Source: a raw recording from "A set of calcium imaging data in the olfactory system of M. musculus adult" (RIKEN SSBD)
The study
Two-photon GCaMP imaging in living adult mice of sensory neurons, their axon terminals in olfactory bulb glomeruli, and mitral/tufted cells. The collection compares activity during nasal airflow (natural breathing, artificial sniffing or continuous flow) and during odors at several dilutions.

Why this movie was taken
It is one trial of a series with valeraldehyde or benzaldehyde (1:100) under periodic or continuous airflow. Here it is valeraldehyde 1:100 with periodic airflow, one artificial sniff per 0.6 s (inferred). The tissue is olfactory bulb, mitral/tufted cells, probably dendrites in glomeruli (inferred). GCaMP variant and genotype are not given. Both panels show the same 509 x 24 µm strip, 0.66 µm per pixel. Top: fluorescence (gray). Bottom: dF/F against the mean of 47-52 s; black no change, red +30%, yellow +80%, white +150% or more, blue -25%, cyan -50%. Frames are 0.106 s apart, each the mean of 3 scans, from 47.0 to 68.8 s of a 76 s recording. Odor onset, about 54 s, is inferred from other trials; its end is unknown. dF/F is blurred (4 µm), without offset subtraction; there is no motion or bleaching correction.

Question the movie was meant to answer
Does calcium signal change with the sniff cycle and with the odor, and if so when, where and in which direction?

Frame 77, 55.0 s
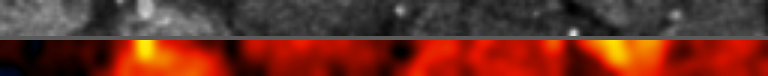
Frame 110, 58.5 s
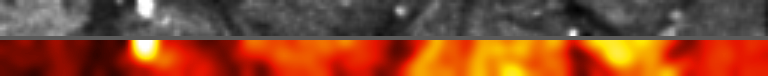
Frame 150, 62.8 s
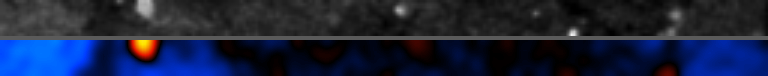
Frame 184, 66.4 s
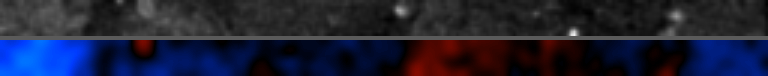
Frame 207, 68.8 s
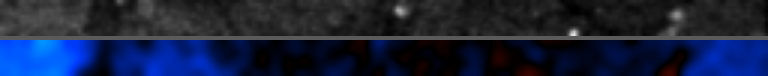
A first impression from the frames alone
A small element gains airflow drive after odor while nearby glomeruli lose theirs. Seen: this spot barely stands out before odor, is active late in the odor period, and stays near 30-35% at 60.7 s when the adjoining glomerulus is below average. It then responds on post-odor sniffs (62.6-66.3 s and again near 68.6 s) at several times its pre-odor peak, holding calcium after the tufts fall. Inference: a short-term potentiation of airflow-driven input, or lasting depolarization of one cell, would make the post-odor change opposite in sign to the depression of the endmost glomerulus. A slow focal drift bringing it into the plane is the main alternative. The steady spot next to it hardly changes, which argues against a large shift.

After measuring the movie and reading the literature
One bulb cell follows sniffs more after odor
After six seconds of an odor, one cell-sized element at the edge of a mouse olfactory-bulb glomerulus gave a calcium rise about 40% larger with each later artificial sniff than before the odor, in 2 of 2 trials with pulsed air, but part of that gain was shared by its own glomerulus and leftover odor in the nose was not ruled out.

Not tested, first: whether odor had cleared from the nose, what equally long odor-free trials do, and axial focus. The cause is therefore open. The evidence is one cell-sized spot in 2 of 2 pulsed-air valeraldehyde trials.

The bulb responds to moving air as well as to odor. Here an air pulse arrives every 0.6 s, valeraldehyde is present from about 54.5 to 60.5 s, and pulses continue. The spot lies at the inner edge of the right glomerulus, with a thin process running towards the tuft; I take it to be a tufted-type cell (inference).

Its swing per sniff rises from 26.7 to 39.3 (x1.47) and, in the repeat, from 30.5 to 41.9 (x1.37). The first reader's 'several times' comes from dF/F. The far-left tuft falls to three quarters, but the spot's own tuft gains 16-19%. Relative to that tuft the extra swing is clear in 126 and marginal in 127; the raised floor appears in both.

Raw-data handling could not easily produce this. Frames average three scans, giving under six samples per sniff, alike before and after odor. Gamma matters to size only: without inverting it the gains are x1.36 and x1.25. Blur affects dF/F, which I did not use for measurement. The excerpt stops at 68.8 of 76 s, so recovery is unseen. Lateral shift is negligible, and a 2-um shift gives at most a third of the increase. Mean and swing do scale together, as focus drift would predict. However, the same time course occurs in both trials, and in two continuous-air trials the cell falls below its earlier level within about a second. Proportional scaling is also expected if calcium has not decayed between pulses.

Those trials argue against simple lasting depolarisation: the elevation was seen only with continuing pulses. They cannot measure gain.

The main rival is residual odor in each sniff, invoked by others for small post-odor transients (PMC6597857). Against it, the response starts low and then rises; the odor-driven middle region returns to its pre-odor mean; and the spot's sniff phase, moved 14-20 degrees by odor, returns to its pre-odor value. The phase test is weak, since the mixture predicts a shift of only 4-7 degrees, and recovering receptors could explain the delay. I leave this rival at 28%.

Lasting post-odor activity and history dependence in mitral/tufted cells are known. What remains new, in the passages read, is an odor-excited element whose clean-air swing is larger for seconds afterwards. The likely source paper could not be opened, and benzaldehyde could not serve as a control.

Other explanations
1. Residual valeraldehyde drawn in by each later sniff (about 28%). For: PMC6597857 ascribes small transients just after odor to incomplete clearance; cell and tuft respond strongly to valeraldehyde and both rise; continuous air would flush the nose. Against: response is lowest right after odor, then rises and holds; the odor-driven middle region returns to its pre-odor mean (18.5 to 18.4; 18.2 to 18.4, against 44-46 in odor); sniff phase does not stay at the odor phase. The phase test is weak: adding the extra amplitude at the odor phase predicts about -7 (126) and -4 (127) degrees, my vector sum, against -3 and +3 observed, so 126 does not discriminate. Recovering receptor adaptation could explain the delayed rise.
2. Glomerulus-wide release from inhibition or rebound, with this cell the brightest member (about 17%, overlaps the best explanation). For: own tuft x1.16-1.19 while left tuft is x0.75. Against: left tuft recovers (+2 to +3 per s) without the spot tracking it.
3. Focus drift (about 5%). For: proportional scaling; spot cut by strip edge. Against: same time course in both trials, none in continuous-air trials, steady neighbours, negligible lateral shift, change shaped like soma and process. Axial motion was not measured.
4. Slow calcium or indicator decay (under 3%). An element at x~46 does decay over 8 s; the spot instead reaches its trough within about 1 s and rises again.
5. Blur or contamination by the tuft (under 5% for the whole effect), but the tuft's own gain does account for part of the swing increase.

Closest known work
Nearest: PMC6597857 (passages opened): two-photon imaging with artificial inhalation; 9.5% of superficial tufted cells (22/231) and 0/89 mitral cells respond to clean air; small transients just after odor ascribed to incomplete clearance. Same: clean-air responses in tufted cells, and post-odor transients. Left as new: a comparison of the clean-air swing before and after odor in one cell, with a rise that starts low and holds for about 6 s.
PMC13066794 (passages opened): lasting post-odor responses in mouse mitral/tufted glomerular dendrites, anticorrelated with the odor response. Differs: here an odor-excited cell stays elevated, sniff by sniff.
PMC3578271 (passages opened): ON, OFF and inhibited juxtaglomerular cells, respiration-locked background firing; no increased coupling after ON responses in the passages read.
PMC6397952 (passages opened): responses depend on the previous sniff's concentration; a sniff-to-sniff effect, not seconds of clean-air gain.
PMC4585128 (abstract only): reduced glomerular odor responses after prolonged odor; resembles the left tuft, opposite sign to this cell.
PMC5719977 (abstract only): mitral cells adapt to odor backgrounds.

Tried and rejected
First sinusoid fits at 1.575 Hz were wrong and were redone at 1.67 Hz, then with the frequency fitted (1.671-1.672 Hz); only a check phases are compared across epochs. Apparent phase advances in a check at fixed 1.67 Hz (spot -12 and -4 degrees) were shared by both tufts and vanish once the frequency is fitted; that fit assumes constant phase before and after in the tufts. Benzaldehyde as control was rejected: before odor the spot is at tuft level (about 25 against 30); its later decline (x0.61, tuft x0.70) says nothing about odor specificity. Continuous-air trials cannot measure swing gain. 'Several times' was rejected as a dF/F effect. Carry-over between trials: 127 starts near 126's pre-odor level (56 against 51), but order and interval are not recorded. Displacement in 124, 125 and 120 is larger (up to 0.3 display px near the dot) but still far below the 3-px native pixel.

